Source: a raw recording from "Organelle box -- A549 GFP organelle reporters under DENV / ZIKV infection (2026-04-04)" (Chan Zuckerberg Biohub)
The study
Live A549 human lung adenocarcinoma cells, each well carrying one GFP-tagged organelle marker, were imaged in 3D every 6 h on an Andor Dragonfly spinning-disk confocal, uninfected or infected with Dengue or Zika virus. The collection pairs organelle reporters with label-free phase.

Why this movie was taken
It is one field of the uninfected control, well A4 (8 fields filmed), a comparison for the PNPLA2 wells given Dengue (A5) or Zika (A6). It was not chosen for what it shows. Left: GFP-tagged PNPLA2, a marker for lipid droplets, as a maximum projection that may not span the cells' whole depth; reduced in size, gamma 0.7, contrast fixed across the set, brightest parts can saturate. Right: one plane of phase reconstructed from brightfield. The archive's predicted nucleus and membrane channels are not shown. Five frames, at 0, 6, 12, 18 and 24 h after the first; 0.352 µm per pixel. No correction for bleaching, drift or focus was added. Cells can move, divide or detach unseen between frames, and fields of one well may overlap and are not independent replicates.

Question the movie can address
In uninfected cells, what do the GFP-PNPLA2 signal and the cells' shape, number and arrangement look like over 24 h, and do they change?

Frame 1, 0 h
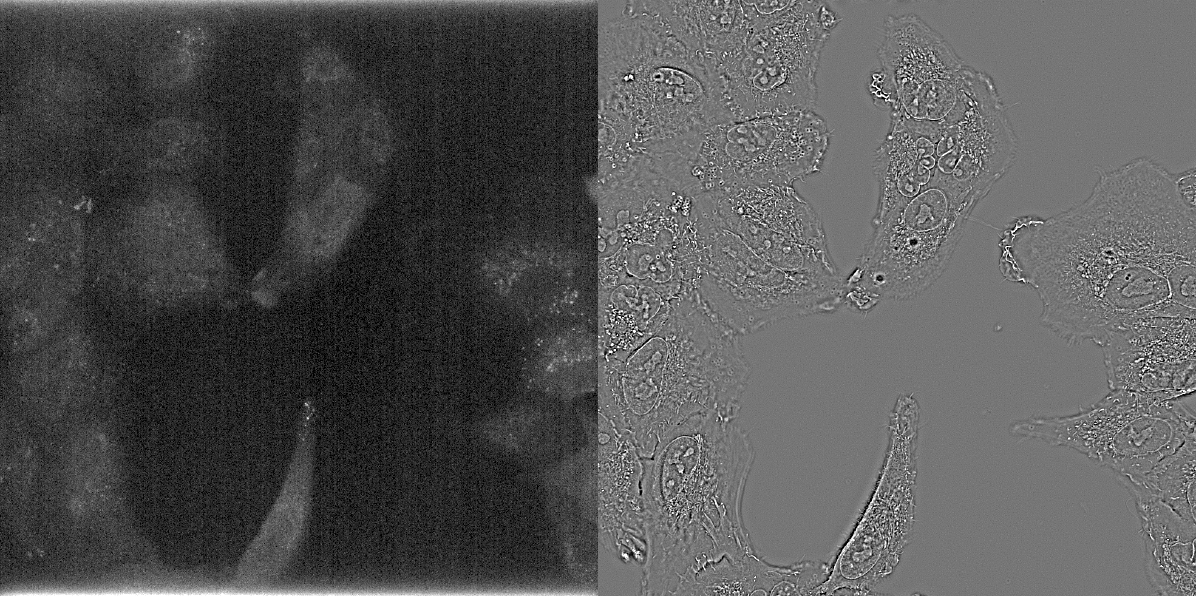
These A549 cells are handling stored fat, and the tagged protein, PNPLA2 (ATGL), is the lipase that starts its release. From other work, PNPLA2 sits partly on lipid droplets and cuts the first fatty acid from triglyceride. CGI-58 activates it and G0S2 inhibits it [PMC3198459], and the freed fatty acids feed mitochondrial oxidation, membrane synthesis and signalling. Dengue virus is known to exploit droplet lipids [PMC3185800], so this uninfected well shows what the enzyme and the cells do without virus over 24 h.

At the start, PNPLA2 is faint and unevenly distributed. Most cells carry a diffuse haze, probably enzyme in the cytosol or ER plus some autofluorescence. Puncta consistent with coated droplets cluster in several cells of the group to the right and at the narrow tip of the lone spindle-shaped cell, and are also scattered through some cells of the left sheet. The puncta mark where enzyme gathers, not how fast it works. The edge of one much more strongly labelled cell just enters the field beside the right-hand group.

The cells are attached, spread and subconfluent: a larger sheet, a small central island and a second group surround open substrate, which makes up nearly 40% of the field. Nuclei have clear nucleoli, and no cell is obviously rounded for mitosis. One cell facing the gap extends a broad, thin lamella, and the spindle cell looks polarised, so both may be migrating, though one frame cannot show movement.

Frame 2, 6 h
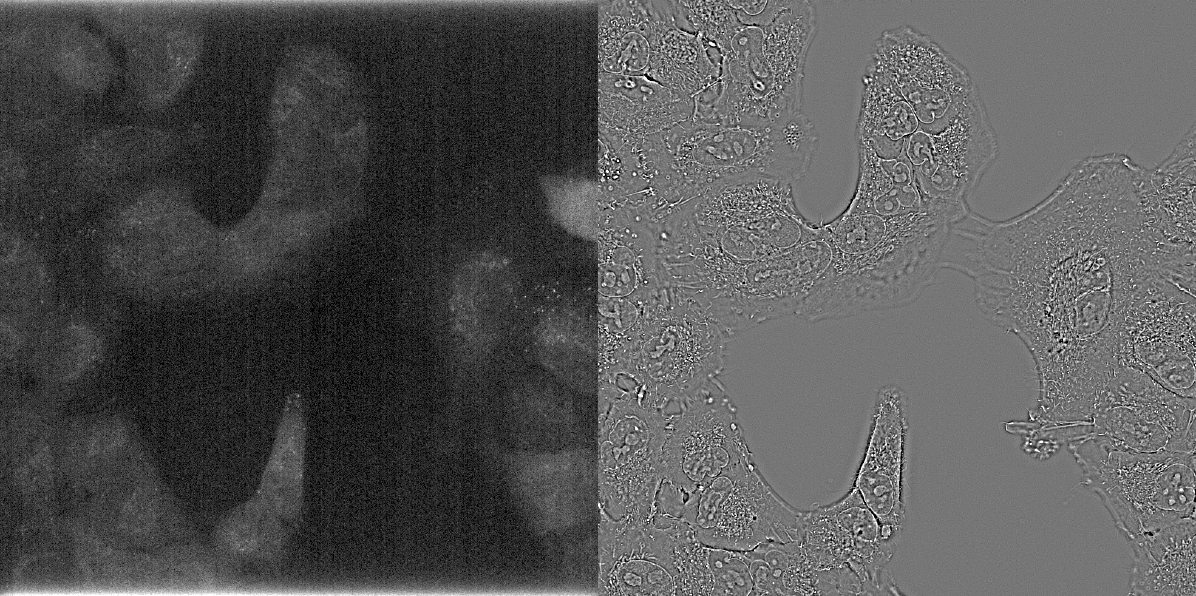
The cells are spreading into open substrate and joining up, as uncrowded epithelial cells tend to do. The central island and the larger sheet, which met only at a narrow point at 0 h, now share a broad bridge with a thin lamella along its lower margin. The lamella-bearing cell across the gap has reached the island through a thin sheet of cytoplasm, and two touching nuclei now lie clear within it. Such advances are probably driven by actin-based protrusion, with new adhesions holding the contacts.

The spindle cell has probably divided. Its tip has barely moved, but a sharp boundary now crosses its base, with one nucleus on each side and nearly the same haze in both cells. A neighbour moving in is possible, but would have to match that haze by chance.

Bright PNPLA2 puncta are about half as many as at 0 h. The left sheet loses most, and the spindle tip dims, while the large cell and its neighbour keep theirs. The haze holds its level, so bleaching is unlikely to be the whole cause; droplets may have shrunk, dispersed or lost enzyme, or focus may have shifted. More of the strongly labelled cell at the right edge is now in view. It is diffuse, without obvious puncta, probably because it expresses more tagged enzyme.

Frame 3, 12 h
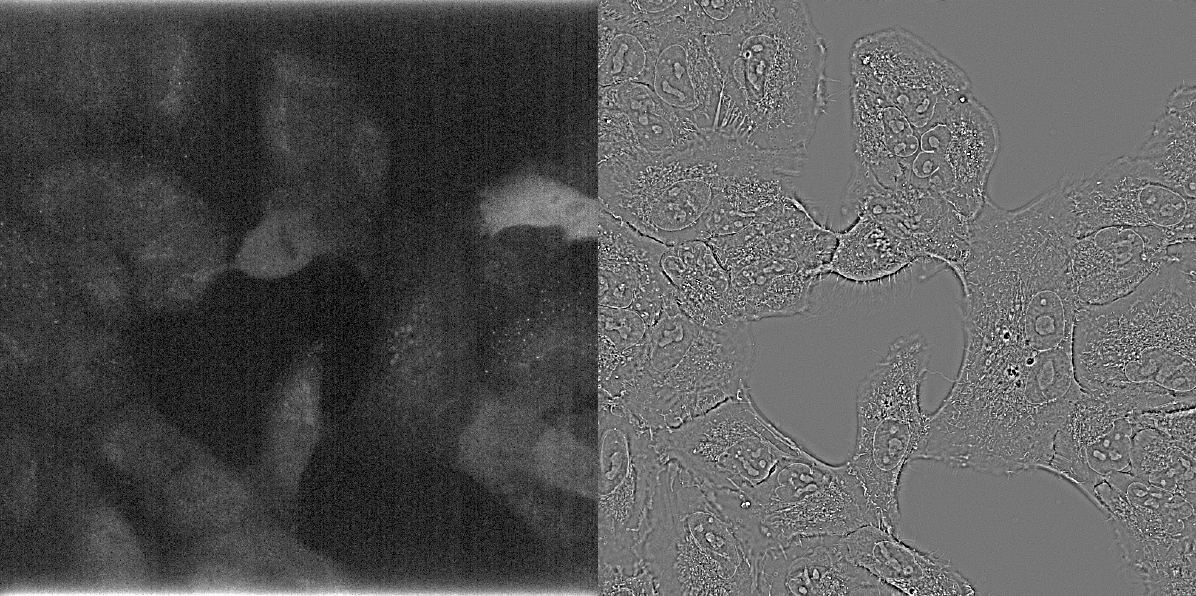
One bridging cell is dividing while its neighbours go on closing ranks. The broad bridge has narrowed to a compact cell with no nuclear outline. It holds a short bar of dense clumps, about 10 µm long, along which the PNPLA2 haze falls by roughly half. Condensed chromosomes near metaphase fit best, since they exclude cytoplasmic enzyme. Fine fibres trail from its lower edge, probably retraction fibres; in other cells, loss of focal adhesions at mitotic entry drives rounding and leaves such fibres [PMC9106588]. Its stronger haze may partly reflect a thicker, rounded cell rather than more PNPLA2.

The large, thin cell on the right has advanced, broadened its contact with the island and reached the spindle cell's flank, so neighbours now encircle a pocket of bare substrate. The spindle cell is wider and flatter, and its tip has moved forward by about 17 µm.

In the large cell, coarse PNPLA2 spots, some ring-like, lie near refractile round bodies beside its two nuclei. Enzyme coating lipid droplets would produce this pattern, though the phase is a single plane. Fine puncta persist in its neighbour, so puncta are not being lost from every cell. The strongly labelled cell has moved further into view and remains diffuse, so more tagged enzyme does not by itself produce visible puncta.

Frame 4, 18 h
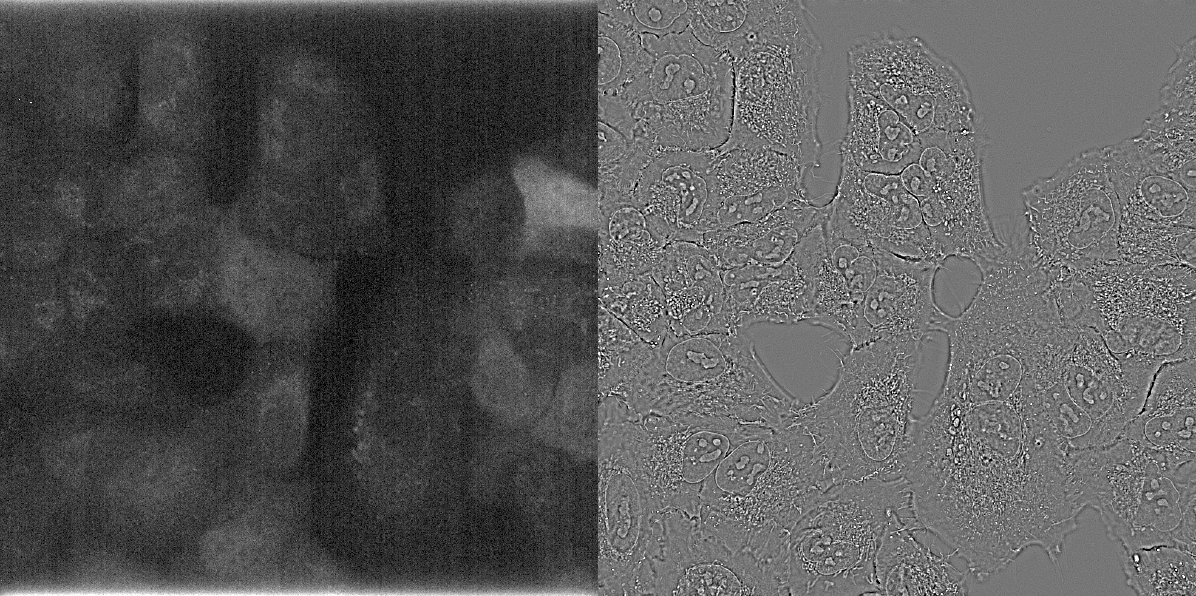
The cells have nearly closed the shared pocket of bare substrate, helped by a division in the bridge. The mitotic cell of 12 h has given way to two nuclei with nucleoli, one of them lobed, under one patch of similar haze. Completed mitosis fits best, though no boundary between daughters is clear, so cytokinesis itself is not shown. The patch covers about twice the area of the 12 h cell and is only slightly dimmer, so respreading occurred but thickness alone does not account for its signal. The former spindle cell has advanced, broadened and joined the bridge, splitting the pocket into three smaller gaps with roughly a quarter of the earlier bare area. Protrusion into free space, then new cell contacts, would explain this filling.

The large cell has spread down over most of the lower gap. Its coarse PNPLA2 spots now line up beside its nuclei, alongside refractile bodies on the side facing the spindle cell. Enzyme-coated droplets, probably repositioned as the cell reshaped, fit best.

Its neighbour's fine puncta are fewer and dimmer, and bright puncta are now scarce across the field, although small clumps stand out in the left sheet. The haze has not fallen with them, so the change concerns the spots, through droplet loss, enzyme leaving droplets or focus. The strongly labelled cell remains diffuse, with about the same area in view.

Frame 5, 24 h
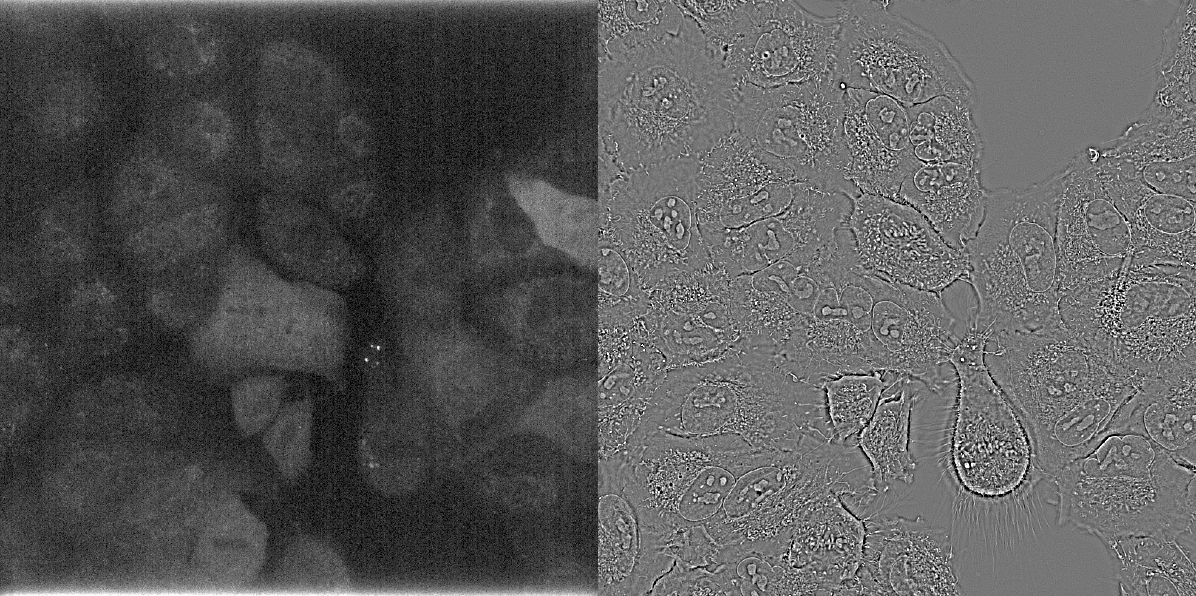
Several cells are now dividing or have just divided, and the large cell is probably among them. It has pulled in most of its spread body, reopening substrate that it covered at 18 h, and is now a teardrop joined to the bridge by a narrow neck, with a fan of fibres trailing from its rounded end. Its two nuclear outlines are gone; a band of dense clumps crosses the body, and the haze is weakest along it. Condensed chromosomes in a binucleate cell rounding for mitosis would fit, the fibres being retraction fibres left where adhesions held. Rear retraction or stress is less likely but not excluded.

Its PNPLA2 spots have separated into a few compact, bright ones in the neck and a cluster along one side of the body, both matching refractile bodies. Droplets carried along as the cell reshaped would fit, and crowding may add brightness.

A clearer metaphase plate, about 12 µm long, excludes the haze from a cell near the lower edge, and a cell above the bridge has thread-like clumps that may be early mitotic chromosomes. Two small, angular cells with similar haze replace the former spindle cell, probably daughters of an unseen division. The bridge patch has broadened and brightened while staying flat, so it probably holds more tagged enzyme. The island has closed its upper cleft with the left sheet. PNPLA2 elsewhere stays mostly diffuse, including in the strongly labelled cell.

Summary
A549 cells store fat in lipid droplets, and PNPLA2 starts its release by cutting triglyceride at the droplet surface; this mechanism is known from other work. Most cells here show a faint PNPLA2 haze, probably enzyme in the cytosol or ER plus autofluorescence. Puncta, probably coated droplets, appear in only some cells.

The cells meanwhile spread, divide and fill open substrate, which falls from about 39% of the field to 11%. At 0 h the sheet, island and right-hand group stand largely apart. By 6 h the island has bridged to the sheet, a lamella reaches it from the right, and the spindle cell has probably divided. At 12 h cells enclose a shared pocket while a bridge cell, in mitosis, retracts its margin; by 18 h two nuclei lie in its place and only small gaps remain. At 24 h neighbours fill much of the field, one cell shows a clear metaphase plate, and a teardrop-shaped cell trailing fibres has left substrate bare again. It is probably the large binucleate cell of 6–18 h, contracted and probably entering mitosis. Protrusion, mitotic rounding and respreading together would explain this remodelling.

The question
Largely yes for the cells. Shape and arrangement clearly change: compare 0 and 6 h for joining, 12 and 18 h for gap filling, and 24 h for retraction. Cell number rises, with roughly 28 nuclei visible at 0 h and roughly 40 at 24 h by eye. Division contributes, as the chromosomes at 12 and 24 h show, but its share against entry from outside cannot be fixed at 6 h intervals.

For PNPLA2, the haze persists at a similar level, while bright fine puncta become fewer, from about 44 at 0 h to 24 at 6 h and a low of 5 at 18 h; compact bright spots then appear at 24 h in one cell. Another uninfected field of the well shows a similar fall with a low at 18 h, and two others decline less, so focus or handling may contribute. The steady haze argues against bleaching alone. PNPLA2 location does not report lipolysis, and one field cannot represent all uninfected cells.

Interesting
1. The large cell has two nuclei from 6 to 18 h, with PNPLA2 spots near refractile bodies. At 24 h the nuclear outlines give way to a clumped band, and fewer, brighter spots sit in the neck and along one side. Droplets may have been carried along or clustered as a binucleate cell rounded for mitosis. I am moderately confident of both the droplets and the mitosis. Neutral-lipid and DNA dyes with imaging every few minutes would test this.

2. The strongly labelled cell stays diffuse from 6 to 24 h, and strongly labelled cells in two other fields of the well are also mainly diffuse. They may have few droplets, perhaps because excess lipase depletes them, or the haze may hide puncta. The diffuse pattern is clear, its cause is not. Oleate loading, with a lipase inhibitor or catalytically dead PNPLA2, would separate these.

3. Fibres trail from the bridge cell at 12 h, which is in mitosis, and from the teardrop cell at 24 h, which probably is. In other cells, focal adhesion loss at mitotic entry leaves such retraction fibres [PMC9106588], so mitotic rounding is the likely cause for the first and the best guess for the second. Faster imaging with actin, adhesion and DNA markers would tell.

